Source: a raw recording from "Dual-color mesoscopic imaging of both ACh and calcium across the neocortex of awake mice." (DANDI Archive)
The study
The authors image acetylcholine (ACh) and calcium together across the dorsal neocortex of awake mice, head-fixed and free to run on a wheel, to ask how ACh varies over space and time and relates to behavioural state and cortical activity.

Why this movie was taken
It is one excerpt of many, from sessions with no stimulus, drifting gratings or air puffs; it was not chosen for its content. C57BL/6J mouse, neonatal AAV injection, imaged through the intact skull. Left: ACh3.0 (extracellular ACh), -1.0 to +1.6% dF/F. Right: simultaneous jRCaMP1b (neuronal calcium), -1.7 to +3.3%. Brighter is higher; zero is a darkish grey. Both hemispheres, anterior up (possibly mirrored); midline and surroundings masked black. Air puff to the back fur 14.9-15.1 s. Scored locomotion: 13.6-16.3 s (starting before the puff), 27.1-47.7 s, and 50.0 s to past the end. Pupil area was also recorded. 200 frames, 0.3 s apart, 0-59.7 s. Haemodynamically corrected; three 10 Hz frames averaged per frame, then filtered and smoothed, so single cells and events faster than 0.3 s are not resolved. No motion or bleaching correction was added. Spatial scale not recorded.

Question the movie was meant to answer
Do ACh and calcium signals change around the puff and the locomotion bouts, where and when, and do the two panels agree?

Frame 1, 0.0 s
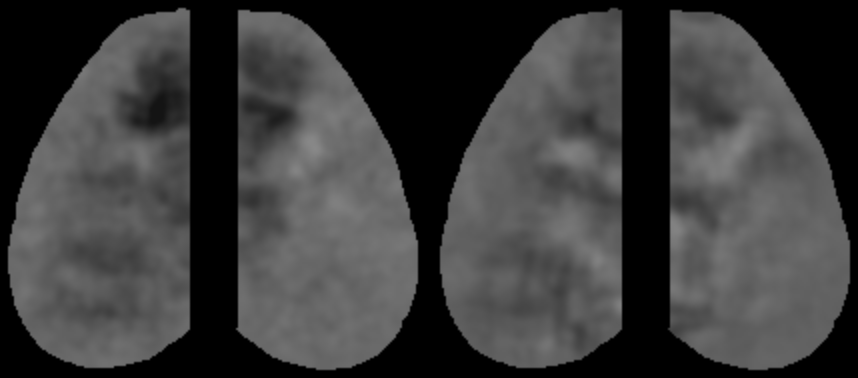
The dorsal cortex of an awake mouse is being read out for a modulator and for local activity at once. Cholinergic neurons of the basal forebrain send axons across the cortical mantle, and the acetylcholine they release acts on muscarinic and nicotinic receptors to alter the excitability of pyramidal cells and interneurons. ACh3.0, a muscarinic-receptor-based sensor on the cell surface, reports extracellular ACh; jRCaMP1b reports calcium entering active neurons, pooled over many somata and neuropil. In other work, cholinergic axons become more active with locomotion and arousal, so the puff and the runs test whether release rises everywhere or by region, and whether calcium follows.

The mouse is not scored as running now, and the cortex is near baseline in both signals. ACh is lowest in medial frontal cortex of both hemispheres, with a weaker dip further back along the midline, which probably reflects low cholinergic tone there in a quieter state. Calcium shows a different, finer mosaic: modestly active patches lie beside less active ones in medial frontal-to-parietal cortex, roughly mirrored across the midline, as expected of callosally coupled spontaneous activity. The two maps share the frontal dip only partly. Residual vascular signal could sharpen some of these edges.

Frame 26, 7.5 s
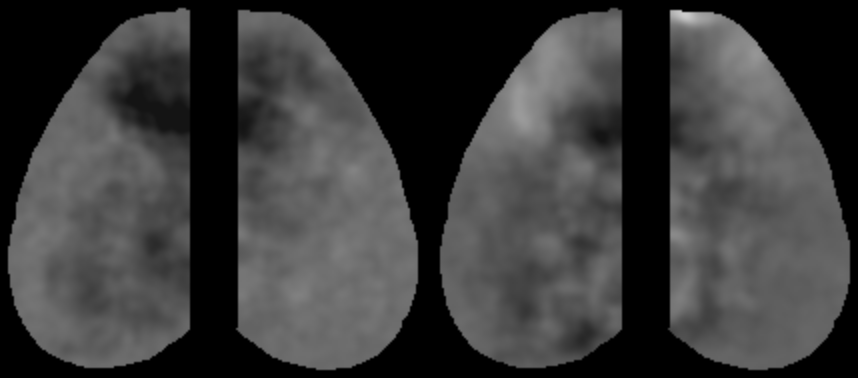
Cortical ACh is not steady in this mouse even without scored running or a puff. It rises briefly and broadly several times, at 1.5–2.1 s, at 3.6 s and most strongly at 6.0 s, when both hemispheres gain about 0.6% within 0.6 s. Each rise is strongest in medial cortex behind the frontal pole and mostly gone within 0.3–0.6 s; ACh is low again now. The basal forebrain probably releases ACh in short bouts during small arousal shifts or facial movements not scored here, and acetylcholinesterase clears it. Rises lasting one or two frames are fast for this sensor, so small brain movements may contribute. Medial frontal cortex swings deepest, reaching the display floor in parts of both hemispheres at 7.2 s. It stays relatively low during most of the rises, but at 6.0 s it rises clearly in one hemisphere. My earlier "quieter state" reading is therefore incomplete: a regional difference or residual haemodynamic signal may contribute.

Calcium follows only loosely. It lifts modestly with ACh at 3.6 and 6.0 s, but posterior-medial patches are also active at 1.2 s, before the first ACh rise. Now anterolateral frontal neurons are more active on both sides, while medial frontal calcium and ACh are low together. Agreement is thus partial, and any puff or running response must exceed these spontaneous swings.

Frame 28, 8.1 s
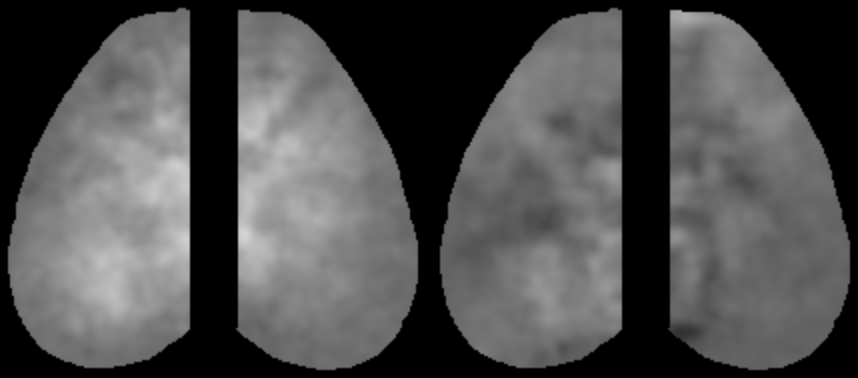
The basal forebrain probably releases another burst of ACh here, with many cholinergic neurons firing together: the cortex goes from a trough to a broad bilateral rise within 0.6 s, with no puff or scored running. ACh is highest first in medial cortex behind the frontal areas, while medial frontal cortex, starting from a deeper trough, is still catching up at 7.8 s. By 8.1 s the rise includes medial frontal cortex on both sides and a posterior-lateral area that is stronger in one hemisphere. Low ACh in medial frontal cortex is therefore not a fixed regional difference. A twitch or whisk could be the trigger, and a small brain movement could add to the signal.

Calcium rises in the same two steps, on both sides but patchily. The medial frontal dip disappears, anterolateral frontal neurons stay active and become more so in one hemisphere, and medial and posterior patches become more active, mainly in the other. The panels thus agree on direction here, but their strongest sites overlap only partly, chiefly in the posterior patch.

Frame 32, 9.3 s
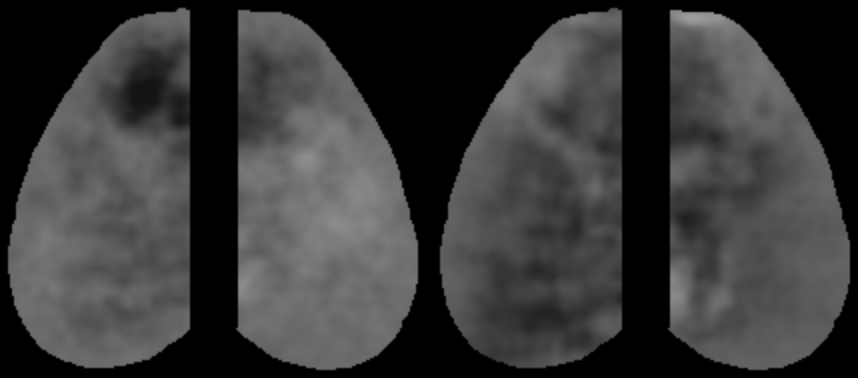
The burst of ACh release ends and the transmitter is cleared within about a second, but not uniformly. Medial frontal cortex declines first, by 8.4 s, while cortex behind it and the posterior-lateral patch stay raised until 8.7 s. By 9.0 s most areas have lost the rise, and frontal ACh has dropped below baseline on both sides, then deepens in one hemisphere while partly recovering in the other by 9.3 s. Cholinesterase clearance after reduced release probably explains the broad fall; the frontal undershoot may mean baseline tone is also withdrawn there, or incomplete haemodynamic correction.

Calcium falls over the same period rather than clearly after it. Neurons outside the frontal areas become less active by 8.7 s, while ACh there is still raised, and activity drops again by 9.3 s, most widely in one hemisphere. Medial frontal activity reaches its low only at 9.3 s, after the ACh dip. A posterior-medial patch in the opposite hemisphere stays active, so the decline is not global. A small spot beside the midline brightens in both signals at 8.4 s: either local co-activation or a shared vascular or motion signal.

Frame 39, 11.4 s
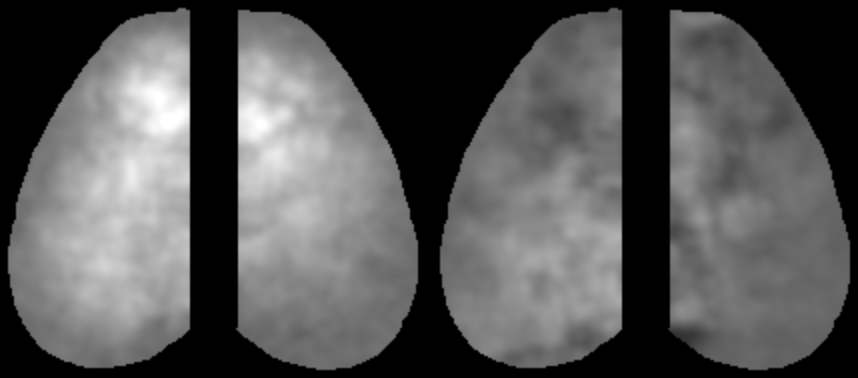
Cholinergic axons probably release the largest ACh burst so far, still before the puff and more than 2 s before scored running. Medial frontal ACh first stays low on both sides from 9.6 to 10.8 s. That outlasts simple clearance of the previous burst, favouring reduced tonic release, though haemodynamic residue remains possible. ACh then rises in both hemispheres within 0.6 s. Cortex behind the frontal areas leads at 11.1 s, and medial frontal cortex overtakes it by 11.4 s, reaching the display ceiling. The 8.1 s burst also reached frontal cortex last, so frontal cortex may be recruited later but swing further. An unscored movement or arousal shift could be the trigger; brain motion could contribute.

Calcium rises one step later and less evenly. It is low at 11.1 s while ACh is already climbing; by 11.4 s neurons in posterior and medial cortex of one hemisphere are strongly active, about 1% up within 0.3 s beside the posterior midline, where posterior ACh is also higher. Only a narrow medial strip rises opposite. Medial frontal calcium recovers only to near baseline, so the panels agree posteriorly but not at the ACh peak.

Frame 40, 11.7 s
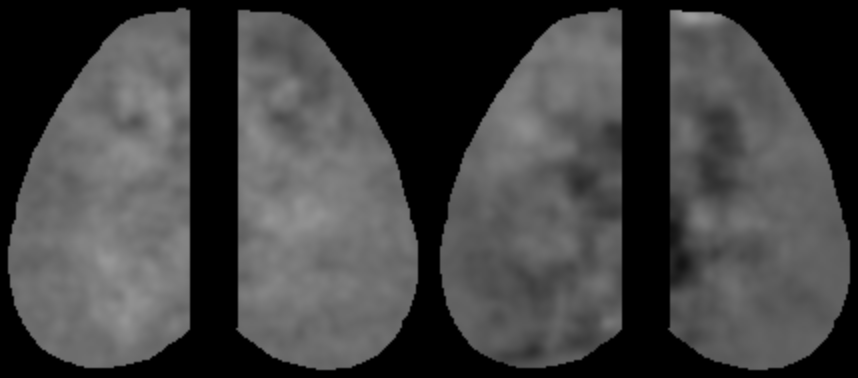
The ACh burst ends almost as soon as it peaked: within one 0.3 s step, both hemispheres drop from a broad rise to near or slightly above baseline. Medial frontal cortex falls furthest, from the display ceiling to a patchwork with small dips below baseline, while cortex further back keeps a faint residue. Cholinergic axons probably stopped firing and cholinesterase cleared the transmitter, but sensor unbinding usually takes a good fraction of a second or more, so so complete a fall suggests that motion or residual haemodynamic signal inflated the peak. My "largest ACh burst" at 11.4 s should therefore be held more loosely.

Calcium falls in the same step, but mostly elsewhere. Neurons in medial cortex become less active on both sides, most deeply beside the posterior midline in one hemisphere, and the opposite posterior patch loses its activity. Anterolateral frontal neurons in the hemisphere with that patch stay active. The panels share a direction, not a pattern; a jump and collapse of both within 0.6 s also fits a brief movement. Both changes still precede running and the puff.

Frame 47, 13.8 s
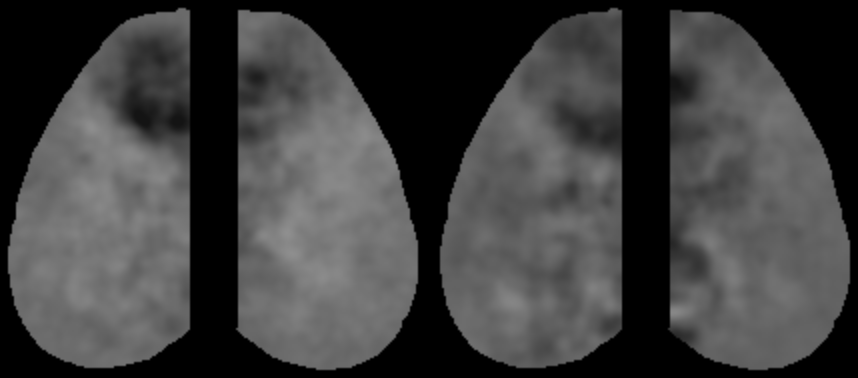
Medial frontal ACh returns to the low level it has held for most of the time since the start, just before the mouse starts running. The fall begins on both sides by 12.0 s, deepens abruptly at 12.6 s and reaches the display floor by 13.2 s, then partly recovers, more in one hemisphere. Cortex behind it dips only modestly and is back at baseline by 13.5 s. Cholinergic axons probably have low resting tone frontally and sustain it elsewhere; basal forebrain subgroups projecting to different areas could allow this. The low is no deeper than at 7.2 s, when no run followed, so it need not be a signal of coming movement, and so sharply bounded a dip could also be residual blood-volume signal.

Calcium changes differently at first. Anterolateral frontal neurons are active at 12.0–12.6 s, mostly in one hemisphere, while a posterior-lateral area there goes quiet, then recovers, with no sustained matching ACh loss. Medial frontal activity then falls on both sides by 13.2 s, together with ACh. The panels thus agree mainly frontally. Running was scored from 13.6 s, yet neither signal shows a broad surge by 13.8 s.

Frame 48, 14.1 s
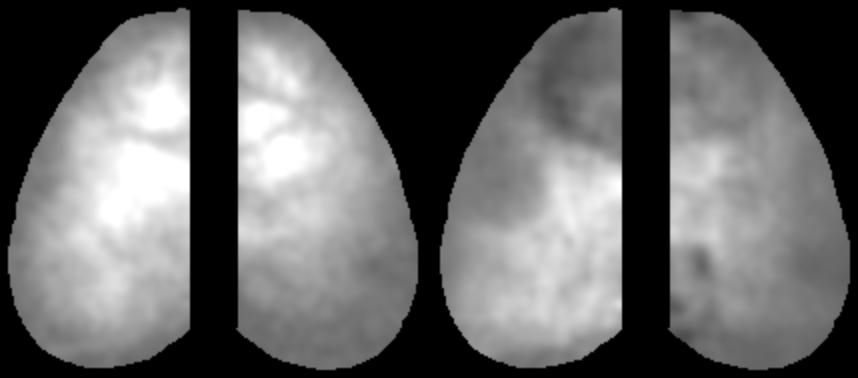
Running onset now brings a strong ACh surge. Within 0.3 s, and about 0.5 s after the mouse starts to run, medial frontal cortex goes from well below baseline to the display ceiling on both sides, as does cortex just behind it. Cholinergic axons probably fire together as the motor and arousal state changes; the puff, still 0.8 s away, cannot be the cause. This exceeds the 11.4 s burst in extent. Posterior ACh rises more in one hemisphere, while lateral and posterior cortex opposite change little. Frontal and more posterior areas rise in the same step, so the frontal lag seen earlier is not resolved here.

Neurons in medial and posterior cortex also become more active, chiefly in the same hemisphere, perhaps reflecting running-related input. Frontal calcium stays low there and is only modest opposite, and a posterior midline patch stays quiet. The panels therefore agree behind the frontal areas but not within them. Thin low-ACh lines across the frontal peak suggest vessels, and movement at running onset could inflate both signals.

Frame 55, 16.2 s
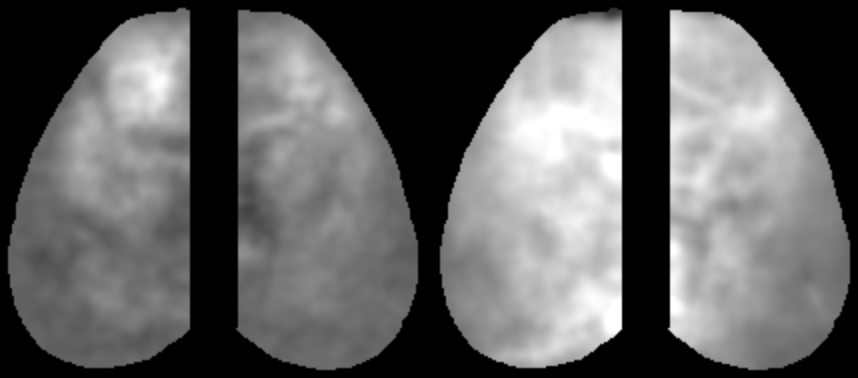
The running-onset ACh surge is brief and ends while locomotion is still scored; the wheel moves only slowly in this bout. ACh holds at 14.4 s, is still broadly raised at 15.0 s, and has fallen to about a third of its peak by 15.6 s. It survives longest in medial frontal cortex, where one hemisphere keeps a strong patch at 16.2 s, while a medial strip behind dips below baseline. This reverses the 9.3 s decline, so frontal release is probably sustained longer here. ACh keeps falling through and after the puff; a small response could be hidden in that decline, although the pupil widens over the next seconds.

Neurons in medial cortex behind the frontal areas peak on both sides at 14.4 s, one step after ACh surged and before the puff. This fits limb and trunk sensorimotor activity at running onset. Calcium does not jump at the puff itself. It rebounds by 15.6 s, most posterior-medially and mainly in one hemisphere; activity eases, then spreads into frontal cortex by 16.2 s with ACh low outside frontal cortex. Puff-evoked input and running are confounded here, and vessel-like lines and an abrupt anterior-edge reversal at 15.6 s suggest some motion or haemodynamic residue.

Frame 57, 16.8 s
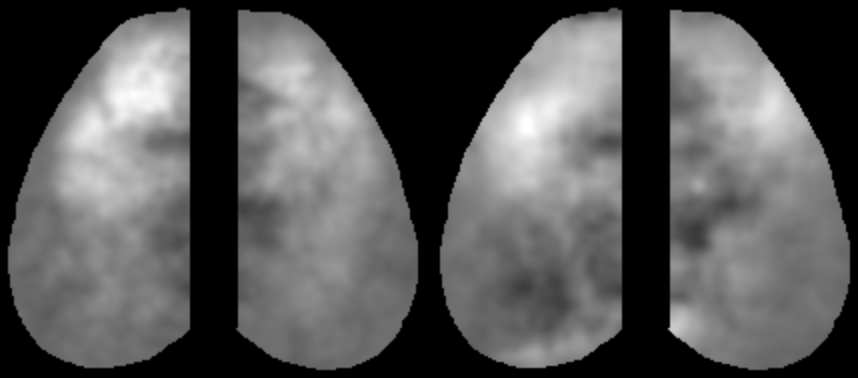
As scored locomotion ends (16.3 s), widespread cortical activity shrinks to a bilateral anterolateral frontal focus. Neurons in medial and posterior cortex lose much of their calcium signal by 16.5 s, and by 16.8 s a posterior patch in one hemisphere and medial cortex opposite are below baseline. Frontolateral neurons stay active on both sides, fading sooner in one hemisphere; this may be motor or orofacial sensorimotor cortex. Loss of running-related drive is plausible, but this bout was slow and the wheel goes on turning at a similar mean speed, about 1.2–1.5 cm/s, so the animal may not have truly halted. jRCaMP1b usually decays more slowly than this, so motion or haemodynamic residue probably exaggerated the 16.2 s peak or this fall.

ACh moves the other way. Release grows in the persisting medial frontal patch of one hemisphere and spreads at 16.5 s into cortex behind and lateral to it, with a weaker rise opposite. The panels now partly overlap frontolaterally, while medial strips are low in both. Cholinergic tone thus does not simply end with scored locomotion; in other mice, facial movements often outlast walking by 1–3 s (PMC10238096).

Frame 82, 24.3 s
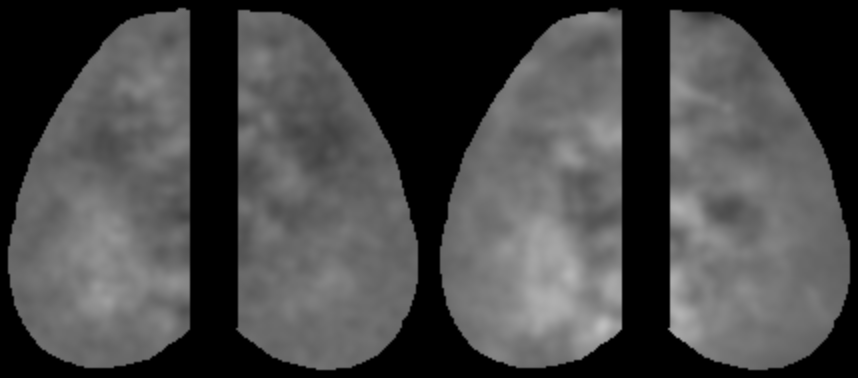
With scored locomotion over but the pupil wide and the wheel still turning slowly, medial frontal cholinergic tone outlasts the bout while neurons across medial and posterior cortex pass through two troughs. ACh stays high in medial frontal cortex of one hemisphere, weaker opposite, through 19.2 s. At 19.5–19.8 s release becomes broad, rising behind the frontal areas and posteriorly on both sides, and it does so again more weakly at 21.3–21.6 s. Frontal ACh is raised once more at 22.5–23.1 s and is near or slightly below baseline now. Persisting arousal probably sustains this release.

Medial and posterior calcium sinks on both sides by 17.4 s and stays low through 19.2 s. It rebounds at 19.5 s, in step with the broad ACh rise, becomes strongly active at 20.7–21.3 s, dips again at 23.1 s and around 24.0 s, and recovers. So the 16.8 s fall was not just the end of an exaggerated peak.

Both troughs accompany raised frontal ACh but lie mainly behind it, so local ACh action does not simply explain them, whereas the 19.5 s recovery may share an arousal drive with ACh. Residual blood-volume signal remains possible, and anterior-edge reversals suggest motion. Now the panels partly agree in one posterior-lateral area, modestly raised in both.

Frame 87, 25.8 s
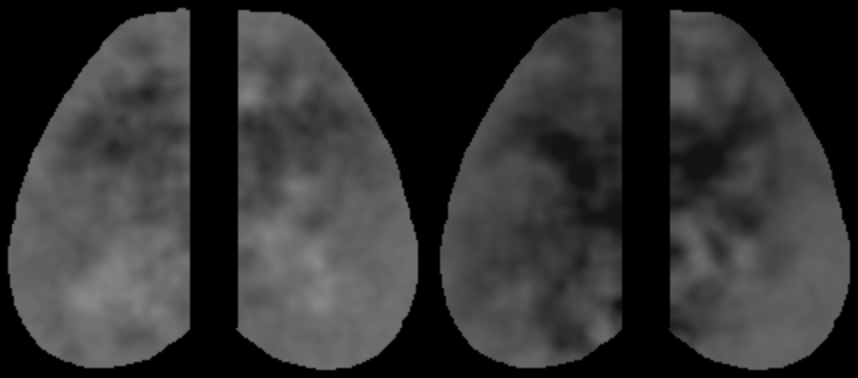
Neurons across medial cortex fall into a third trough, with the mouse still not scored as running. Calcium drops first in frontal cortex, by 24.6–25.2 s, then spreads backward. By 25.8 s it reaches the display floor on both sides in medial cortex behind the frontal areas, so the true depth is unknown. One hemisphere is lowered widely, while lateral cortex opposite changes less, so the loss is not uniform. Synchronised withdrawal of excitatory drive is one possibility, but the pupil is still wide, so this is not a clearly quiet state; residual blood-volume signal is another.

ACh first moves the opposite way: release rises modestly on both sides through 25.2 s, in frontal cortex and behind it. It then falls below baseline in both by 25.8 s, while posterior ACh declines only to about baseline. Calcium thus falls before ACh, so ACh withdrawal probably does not start this trough. Unlike the two earlier troughs, this one deepens as frontal ACh falls, weakening any fixed link with raised ACh. By 25.8 s the panels agree anteriorly but diverge posteriorly, more than a second before scored running.

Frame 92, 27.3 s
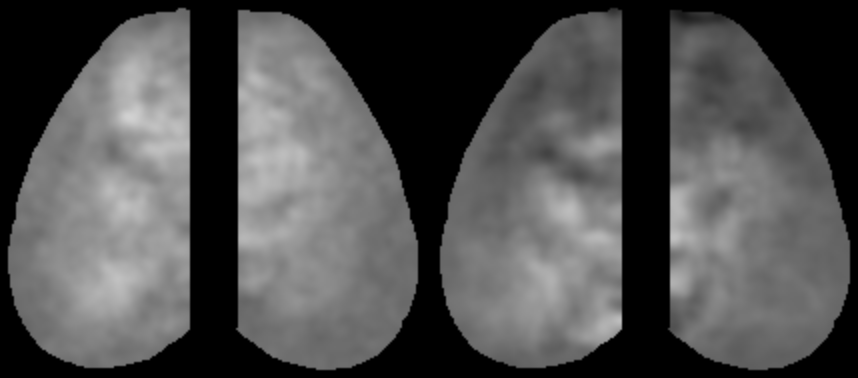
Cholinergic axons probably switch from a frontal lull to broad release as the mouse prepares to run. Medial frontal ACh sinks to the display floor on both sides at 26.4 s and is low behind it too, while the most posterior cortex stays near or slightly below baseline. By 26.7 s, about 0.4 s before scored running, ACh is above baseline across most cortex. It strengthens by 27.3 s, most in medial frontal cortex, the cortex just behind it and a posterior-lateral patch of one hemisphere. In other mice, whisking starts 0.5–5 s before walking (PMC10238096), so facial movement or arousal could trigger this early release.

Calcium recovers later. The trough spreads to frontal and posterior-medial cortex by 26.4 s and begins to lift at 26.7 s. Only at 27.3 s, just after running starts, do medial and posterior neurons become clearly active on both sides, while frontal calcium stays near or below baseline.

As in the first bout, a frontal ACh dip precedes the surge and the panels agree mainly behind frontal cortex; here, with no puff, ACh rises before running. ACh may aid the calcium rise, but a shared arousal or motor command is equally possible, and movement may sharpen the streaks at 27.3 s.

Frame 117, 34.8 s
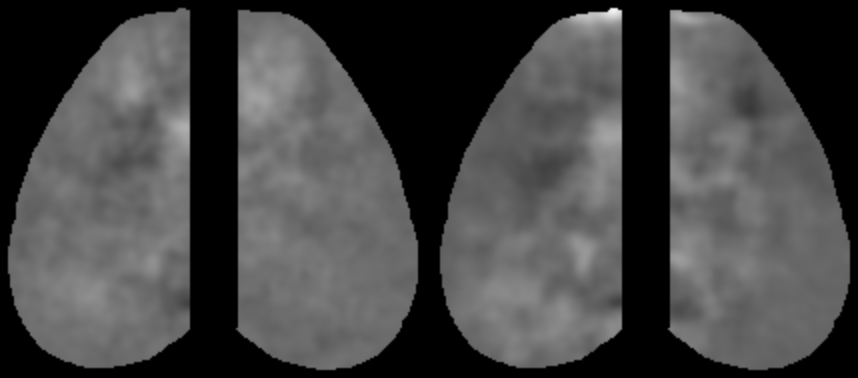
Cholinergic release does not stay high just because the mouse keeps running. The onset surge has subsided almost everywhere by 28.5 s. A second, weaker ACh rise at 29.4–29.7 s is strongest in medial and posterior cortex, after a frontal dip at 29.1 s. By 30.9 s it has faded to below baseline, and from 32.4 s only modest medial frontal elevations remain while ACh behind them is slightly low. The pupil is at its widest around 33–36 s with the mouse running fast, so ACh does not simply follow arousal or speed here. In visual cortex, cholinergic axons stay active throughout a run (PMC11281783), so either release adapts in this mouse or baseline correction hides a slow component.

Neurons stay engaged longer. Posterior calcium in one hemisphere falls at 28.2–28.5 s, then recovers from 28.8 s as a posterior-medial wedge opposite, probably retrosplenial cortex, becomes strongly active. The hemisphere-biased loss returns more widely at 32.4 s. At 33.6–33.9 s medial neurons are active on both sides, now into frontal cortex, without matching ACh behind it, so sensorimotor drive is the likelier source. The panels agree best at 29.7 s; now they share one low frontolateral patch and a raised spot beside the midline. The anterior-edge calcium reversal suggests motion.

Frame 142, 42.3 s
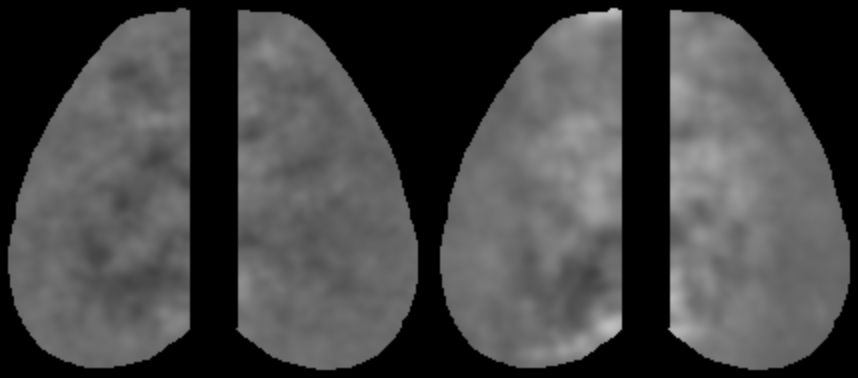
Continued running does not hold either cholinergic tone or neuronal activity up. Medial frontal ACh only fluctuates around baseline, slightly raised at 36.0–36.3 s and below it at 37.8 s. Behind it ACh falls below baseline on both sides by 36.9–37.2 s, most deeply beside the posterior midline. It partly recovers by 38.7 s and 39.9–40.5 s, then dips again at 41.1 s and is still patchily low now. Cholinergic axons probably fire less while the wheel keeps turning fast; the pupil narrows over this stretch but is still wide, so falling arousal is only a partial explanation.

Posterior-medial neurons opposite the biased hemisphere are active at 36.0 s, and medial activity then falls on both sides at 36.6–36.9 s. It soon recovers opposite, but in the biased hemisphere the posterior loss persists with brief breaks and is widest and deepest at 40.8–41.1 s, so my "neurons stay engaged longer" holds only until about 36 s. At 42.3 s medial neurons rebound on both sides while ACh does not, so the recovery needs no fresh ACh rise; sensorimotor drive is likelier. The panels agree broadly in the two falls, though not in their deepest sites; running-related blood-volume residue could contribute to both.

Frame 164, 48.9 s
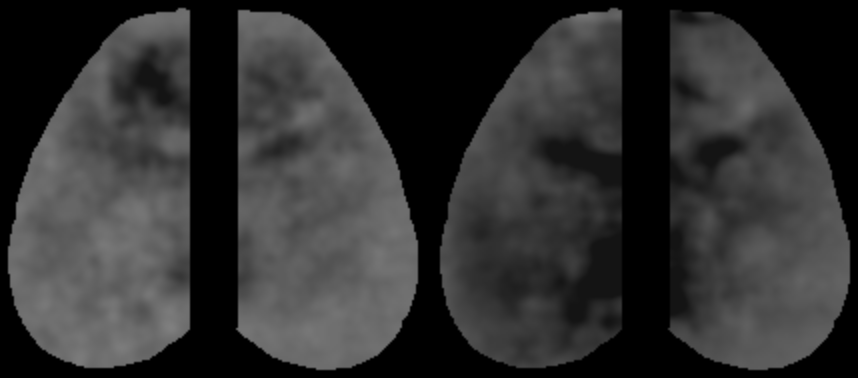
As the mouse slows and stops (scored end 47.7 s), neurons across medial and posterior cortex fall into deep troughs. Posterior activity in the biased hemisphere recovers by 42.9–43.5 s, fails from 44.1 s, and collapses at 45.6–45.9 s, reaching the display floor. It then recovers briefly at 46.5 s, least beside the midline. By 48.9 s calcium is again at the floor along the posterior midline and behind the frontal areas on both sides, while lateral cortex opposite stays nearer baseline. Locomotion was still scored during the first collapse, but mean wheel speed falls from about 11 to 1.5 cm/s from 45 s on, so lost sensorimotor drive could deepen both troughs; it does not explain the decline already under way at 44.1 s. Blood-volume residue remains possible.

ACh falls with calcium at 45.6 s, then surges only in medial frontal cortex at 46.2–46.8 s and is low there and behind it by 47.7 s. It now partly recovers behind the frontal areas and posteriorly while calcium sinks, so low ACh there does not explain the trough. Cholinergic axons probably withdraw frontal release, unlike after the first bout, so persistent frontal tone is not a fixed aftermath of running. The panels agree partly in frontal cortex and diverge behind it.

